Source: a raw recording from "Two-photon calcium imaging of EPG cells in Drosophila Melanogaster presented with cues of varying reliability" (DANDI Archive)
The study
The authors image EPG neurons, the head-direction (compass) cells of the Drosophila central complex, in head-fixed flies walking on an air-supported ball with visual and/or wind cues. They ask how cue reliability shapes the head-direction signal and how cues are combined and learned.

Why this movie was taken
It is one of many recordings, not selected for its content and possibly uneventful. An adult female (fly 62, 60D05/GCaMP7f) sees a bright stripe rotating in open loop, independent of her turns; its speed, direction and position are not in the file. GCaMP7f brightens with calcium. The protocerebral bridge runs across the frame; each half maps the full circle of directions. Top: fluorescence, mean of 12 planes. Bottom: rise above each pixel's 20th percentile, where leftover brain movement also shows. 138 frames cover 0-29.88 s (about 0.22 s each, two volumes averaged); rigid in-plane motion correction, smoothing, fixed contrast, no bleaching correction. Depth is lost; scale not recorded; the picture may be rotated or mirrored. Cumulative heading on the ball, sampled each second to 27 s, includes 0° at 0 s, -62° at 1 s, -63° at 11 s, -166° at 13 s, -256° at 24 s and -174° at 27 s.

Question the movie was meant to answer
Where along the bridge is EPG calcium raised, and does its position or strength change while the stripe rotates and the fly turns?

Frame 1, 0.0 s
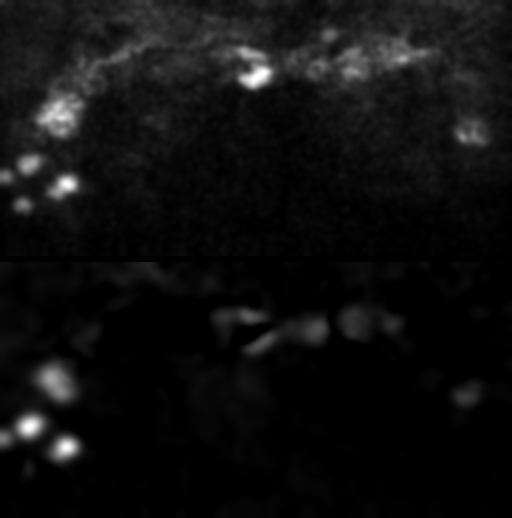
The system is the fly's compass. EPG neurons take input in the ellipsoid body and send axons to the glomeruli of the protocerebral bridge, the arch crossing the field here. Other work shows that recurrent excitation and broad inhibition confine their activity to one "bump" whose position tracks heading. Because each half of the bridge maps the full circle, one heading should give one patch of calcium per half, and turning should shift both patches the same way along the arch. Self-motion and visual input both push the bump. This stripe ignores the fly's turns, so the two cues can disagree, and the recording probes whether the bump follows either.

At the start, GCaMP7f reports raised calcium in the outermost part of one half, more weakly at the far end of the other, and around the midline into the inner glomeruli of that second half. Ends and midline active together would fit a single heading where the map wraps around, though this is inferred. The strongest rises are in round spots beyond the more active end, probably EPG cell bodies. The midline structure is bright in raw fluorescence but rises only along its edges, so this frame cannot separate activity in inner EPG terminals from brain movement. One frame cannot show direction of travel.

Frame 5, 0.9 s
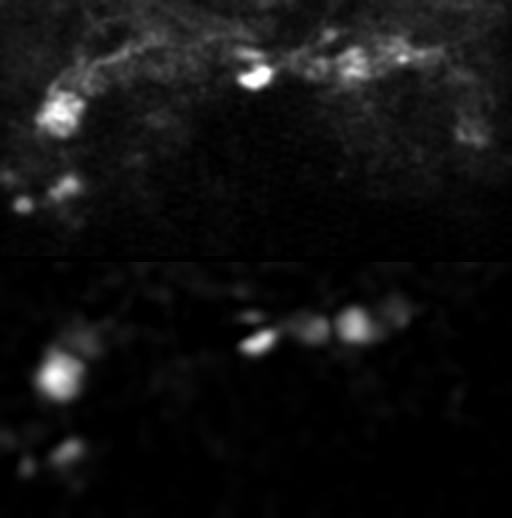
The compass bump moves a short way along the bridge, and both halves shift the same way, as expected if paired copies of one heading signal move together. In the more active half, calcium rises in the outermost glomerulus and then in its inner neighbour, strongest around 0.4-0.7 s. In the other half, the glomeruli just beyond the midline brighten as the far end fades. By 0.9 s the neighbour has dimmed and the second half has weakened slightly, so the bump has partly settled back with its main peaks still in place. The fly turned 62° within this first second, so self-motion could have contributed, but a turn that size would have shifted the bump by more than one glomerulus for good, and the stripe's position is unknown.

Two of the presumed cell bodies vanish within one 0.22 s step, a third dims by about a third and a fourth brightens. Opposite changes in neighbouring somata, at a speed too fast for GCaMP7f decay, point to brain movement in depth, so their early "rise" is weak evidence of activity, and some of the first bridge change may share that cause.

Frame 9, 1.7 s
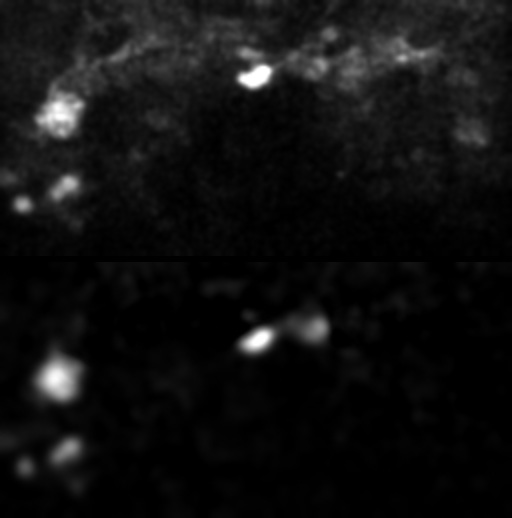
The compass bump keeps sliding back along the bridge, and again the two halves agree. In the second half, the glomerulus that dominated at 0.9 s fades to about half by 1.1 s and is gone from the rise signal by 1.3 s, while its neighbour toward the midline holds and brightens slightly, becoming that half's main glomerular peak. In the other half, the outermost glomerulus stays strong as the faint activity in its inner neighbour disappears. From 1.3 s the pattern is nearly steady.

The stepwise fade fits EPG cells that stopped firing while GCaMP7f released its calcium. Brain movement is a poor explanation, because adjacent glomeruli and the cell bodies barely dim. Other work suggests that inhibition, including from Δ7 neurons in the bridge, silences EPG cells outside the bump, which probably sharpens it here. The fly's heading changed by only 9° between 1 and 2 s, small against the 45° that one glomerulus covers, so a turn probably did not drive the shift; the stripe, or the ring settling by itself, is likelier.

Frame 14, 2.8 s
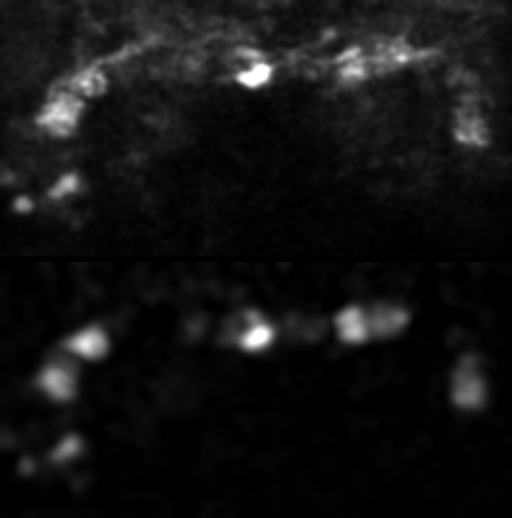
The compass bump reverses direction and travels fast, about one glomerulus in 0.4 s, with the two halves again moving together. After holding still until 2.0 s, the more active half hands its peak from the outermost glomerulus to the inner neighbour by 2.4 s. In the other half, the glomerulus beside the midline fades as the next two outward light up. In other work, PEN neurons drive such shifts during turns, while visual ring neurons can reposition the bump by inhibition. The fly turned only 22° between 2 and 3 s, half of what one glomerulus covers, so a turn alone fits poorly.

From 2.6 s the pattern stops being a simple slide. A second, weaker location appears in both halves at once: toward the far end of the second half, and several glomeruli inward from the main peak in the first half, with quiet glomeruli between. By 2.8 s it has shifted on toward the second half's tip and the midline, and the outermost glomerulus has brightened again, while the earlier peaks persist, slightly dimmed. The presumed cell bodies stay steady, arguing against gross brain movement. Matched second peaks suggest that another heading is competing rather than that the bump is only broadening, though slow GCaMP7f decay prolongs the overlap.

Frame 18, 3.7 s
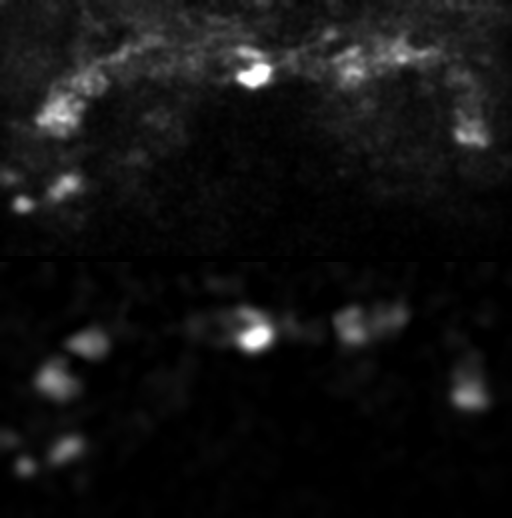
The compass ring holds two locations at once, and they draw together across the wrap of the map. The main bump backs up: the outermost glomerulus of the more active half overtakes its inner neighbour at 3.1 s, and that neighbour fades until 3.5 s. In the other half, the more outward of the two active glomeruli fades in parallel. Meanwhile the second location advances the other way, strengthening at the second half's far end, above all at its tip, and around the midline. On a circular map the far end and the outermost glomerulus of the first half are neighbours, so the competing location seen from 2.6 s and the retreating bump meet there, with residual GCaMP7f signal adding overlap.

At 3.7 s both faded glomeruli brighten again and the outermost one dims, hinting at another reversal. Steady presumed cell bodies and opposite changes in neighbours argue against brain movement. Outside the midline the peaks are weaker than at 2.8 s, so the ring probably holds a broader, less settled estimate. The fly's heading changed by only 7° between 3 and 4 s, so its own turning is an unlikely cause; the stripe could be pulling on a bump that does not yet follow it, but its position is unknown.

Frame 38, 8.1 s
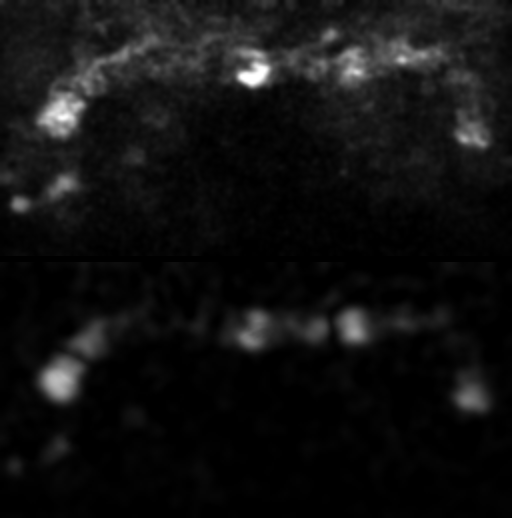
The compass bump makes a longer round trip along the bridge, with both halves still in step. The reversal hinted at by 3.7 s was brief: the inner neighbour peaked again at 3.9 s while the far end dimmed, and then calcium retreated until 5.2 s, leaving the outermost glomerulus of the more active half, the midline region and, more weakly, the other half's far tip. The bump then advanced quickly. At 6.1-6.3 s a weak second location flickered at the far end and the midline side, as at 2.6 s. By 6.5 s the outermost glomerulus was silent, its inner neighbour was at its brightest of the interval, and the next one inward had joined; the second half's pair matched this outward shift as its far end went quiet. By 8.1 s the bump had largely returned.

The strong peak at 6.5 s suggests the broad, weak state was temporary; in other work, bump amplitude rises with turning speed (PMC5440168, PMC9729112). The fly turned 29° between 5 and 6 s and back by 15° between 7 and 8 s, far less than the bump's swing, so self-motion cannot account for its size. A stripe that captures the bump for part of each pass could, though this is a guess. One presumed cell body and the midline structure drop abruptly near 7.4 s, probably from brain movement in depth, but this cannot explain the paired glomerular shifts.

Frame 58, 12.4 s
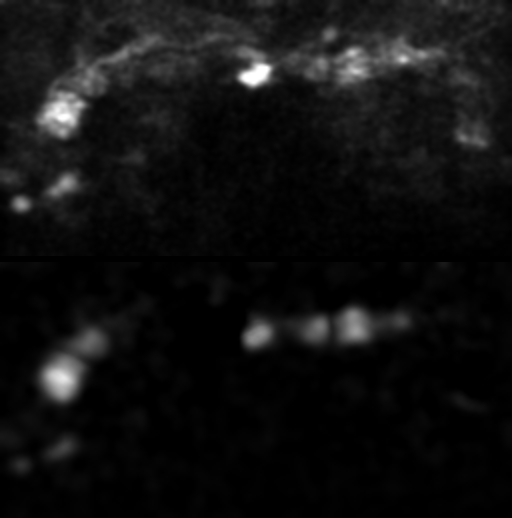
The compass bump rocks over about one glomerulus instead of sweeping around the map, and both halves stay in step. By 8.7 s it has finished its return, with calcium confined to the outermost glomerulus of the more active half and the midline region and first glomerulus of the other, and it looks the same at 9.6 s. It then advances by 10.0 s, retreats by 10.7 s with the far tip of the second half briefly joining, advances again by 11.8 s and has mostly retreated by 12.4 s. Second-half glomeruli peak most strongly when advanced, in raw fluorescence too. Just before the first advance one presumed cell body dims abruptly, perhaps from brain movement, but the bodies are steady when the same pattern recurs at 11.8 s.

The fly barely turned during the first excursion: heading stayed between -54° and -63° from 8 to 11 s. That excursion therefore did not need a turn, which leaves the stripe or the ring's own dynamics. From 11 to 12 s the fly turned 42°, and it was still turning until 13 s, yet the bump was nearly back in its old place by 12.4 s. The compass is thus not simply adding up the fly's turns here; vision may be overriding them.

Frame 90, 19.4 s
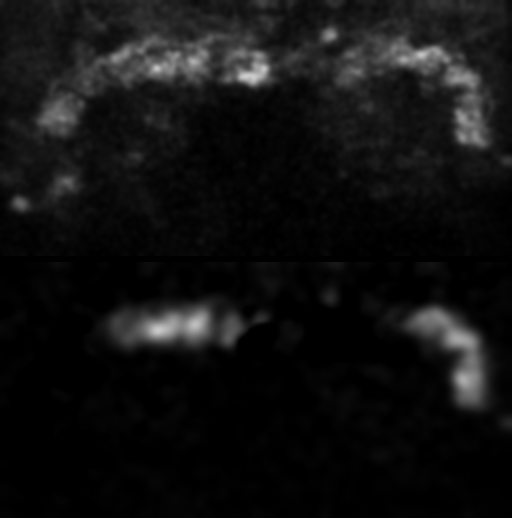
The compass bump leaves the small region it had been rocking across twice, the second time relocating several glomeruli, and both halves shift the same way. From 12.6 to 13.3 s calcium is compact in the outermost glomerulus of the more active half and beside the midline. By 14.0 s it has advanced to the inner neighbours and is strong; by 15.3 s it spreads inward to the middle of the first half and outward in the second. At 15.7 s this collapses into weak, spread signal, and by 16.1 s the bump is back at the outermost glomerulus and midline, where it holds until 17.2 s. It advances again at 17.4 s, and by 17.7 s a second peak stands several glomeruli further on in each half. Old and new peaks persist together until about 18.5 s with quiet glomeruli between at first; by 19.4 s only the new, broad location remains. One location therefore replaces another. Calcium here can fall by half in one or two frames, so slow GCaMP7f decay alone does not explain so long an overlap.

The fly turned steadily from -105° at 12 s to -236° at 17 s, yet the bump sat in the same place near 13 and 17 s, and it relocated while heading changed by only 16° net from 17 to 19 s. Self-motion explains this poorly; the stripe probably drove it.

The midline structure dims as the bump departs, so it probably includes active inner EPG terminals, although a sharp extra drop at 18.1 s, shared by the cell bodies, looks like brain movement.

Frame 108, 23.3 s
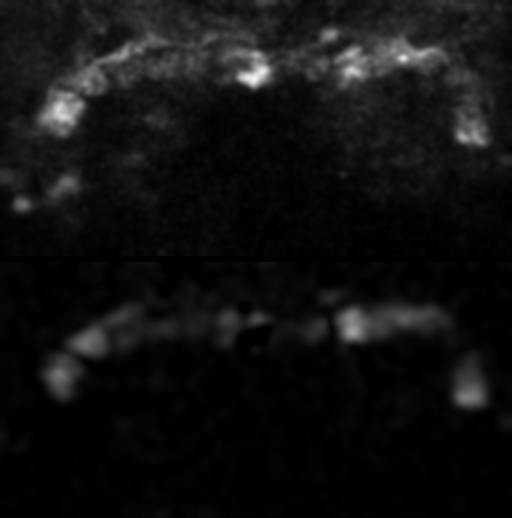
The compass bump completes its trip around the map and returns to its familiar region from the opposite side. From 19.4 to 20.7 s, calcium in the first half drains toward the midline while its outermost glomerulus lights up; the second half's signal shrinks to its far tip as activity reappears near the midline. Both halves thus cross the wrap together, supporting the circular map inferred earlier.

By 21.4 s the bump has hopped on to the inner neighbours and is bright, with a weaker trail ahead of it. At 21.8-22.2 s activity splits: the second half's far tip and the innermost part of the first half rise to their strongest, while the inner neighbours stay active at about half to two thirds of their range. By 22.7 s the bump is gathered again at the inner neighbours and the next glomeruli on, and at 23.3 s it is weak and spread. The presumed cell bodies stay steady through the split, arguing against brain movement. Two separated locations alternating in strength probably reflect competing inputs, though changing walking drive could add to it.

Heading changed by only 26° between 19 and 21 s while the bump covered more than half the map, so self-motion fits this poorly and the stripe probably carried it. Midline terminals brighten by 20.7 s and dim at 21.4 s as the bump passes, supporting real activity there.

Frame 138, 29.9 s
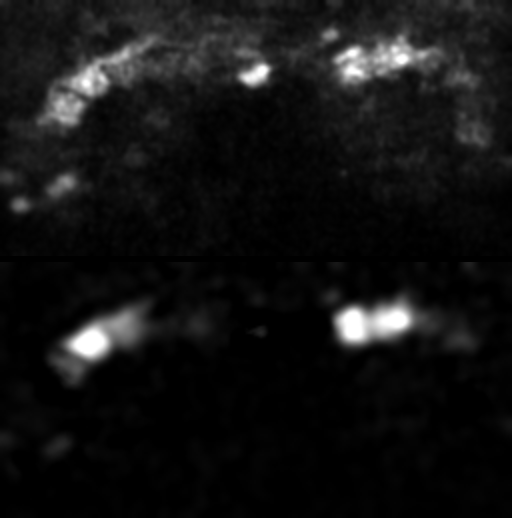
The compass bump makes a second trip around the map in the same direction as the first, then condenses. From 23.8 to 24.9 s it gathers in the outermost glomerulus of the first half and beside the midline. At 25.1-25.7 s it advances, and again two separated peaks appear in each half: one at the inner neighbours, the other several glomeruli further on. By 26.2 s calcium covers most of the first half but its outermost glomerulus is silent; the second half matches. The signal then concentrates in the middle, weakens by 27.0 s and slides toward the midline in the first half and to the far end of the second. By 27.5 s activity crosses the wrap to the outermost glomerulus and midline, where it stays compact until 28.6 s. It then hops inward about one glomerulus by 29.0 s, with the strongest peaks of this interval, and holds.

The broad phase probably reflects competition between two locations, and the compact state a stronger estimate. Heading reversed, +82° from 24 to 27 s after a mainly negative drift, yet both circuits ran the same way. This favours visual drive, though the stripe's position is unknown. Presumed cell bodies brighten while the outermost glomerulus is active and dim a few tenths of a second after it falls silent, as expected of slower somatic calcium in cells serving that glomerulus, though slight brain movement could add to it.

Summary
EPG neurons hold heading as a bump of calcium in each half of the protocerebral bridge. In other work, recurrent excitation and inhibition sustain the bump, and turning and visual signals move it. Here the paired patches shifted together, as expected of one circular map. From 0 to about 13 s, the bump mainly rocked by about a glomerulus around the outermost glomerulus of one half and the midline region of the other, with a larger excursion at 6.5 s and weak second locations flickering at 2.6-5 s and 6.1-6.3 s. From 14.0 to 15.3 s it advanced and spread to the middle of the first half, but by 16-17 s it was back. Between 17.4 and 19.4 s it relocated several glomeruli, with old and new peaks coexisting, and by 21.4 s it had crossed the wrap and completed a circuit. After a split at 22.0 s, a second circuit in the same direction followed, two-peaked at 25.5 s, broad at 26.2 s, compact at 27.5 s and very bright at 29.0-29.9 s. GCaMP7f decay blurs fast transitions. The presumed cell bodies follow the outermost glomerulus with a lag of about 0.4 s, so they are probably active somata, but abrupt drops near 0, 7.4 and 18.1 s look like brain movement.

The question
Largely answered for where and how; partly for why. Calcium rises in matched patches in the two halves, and both position and strength change: compare 1.7 s (outermost glomerulus and midline), 19.4 s (broad, middle of the first half and outer part of the second) and 29.9 s (inner neighbour and matching pair, bright). The fly's turns explain little: from one second to the next, bump movement and heading change are uncorrelated (r = -0.02 over 27 s), the bump was in the same place near 13 and 17 s although heading drifted 70° between, and it swept most of the first circuit while net heading changed by only 10° (17 to 21 s). Together with the rhythm described below, this favours the stripe. Stripe position is missing and heading is sampled only each second, so the match to the stripe, and any smaller effect of turning, cannot be measured.

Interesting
1. The outermost glomerulus's inner neighbour switches on at about 2.4, 5.9, 10.0, 13.7, 17.4, 21.2, 25.1 and 28.8 s, roughly every 3.8 s, with extra onsets near 0.4, 3.9 and 11.8 s. The whole bridge pattern recurs at this interval, also in another open-loop recording of this fly and in two of a second fly (one of those also at half the interval), and in one of them while that fly stood still for ten seconds. In a closed-loop recording the pattern recurs instead about every 14 s, close to the time that fly took to turn once. A third fly in open loop showed no clear rhythm. A rotating stripe probably paces this, first tugging the bump and later carrying it around. I am confident of the rhythm and fairly confident of the cause. Test: align to the stimulus log and vary stripe speed.

2. At 17.7-18.5 s, and again near 22.0 and 25.5 s, two separated peaks coexist in each half. The ring may jump between locations when visual input conflicts with its current estimate. Confidence is moderate: calcium elsewhere can fall by half in one or two frames, so slow decay alone does not explain overlaps of up to about 0.8 s, but fast alternation within a frame could. Test: image faster, or flash a stripe at controlled offsets.

3. The bump alternates between broad or split (15.7, 22.0, 26.2 s) and compact (24.6, 28.1 s). This could reflect competing cues or walking drive. Confidence in the cause is low. Test: compare bump width with walking speed, in darkness and in closed loop.

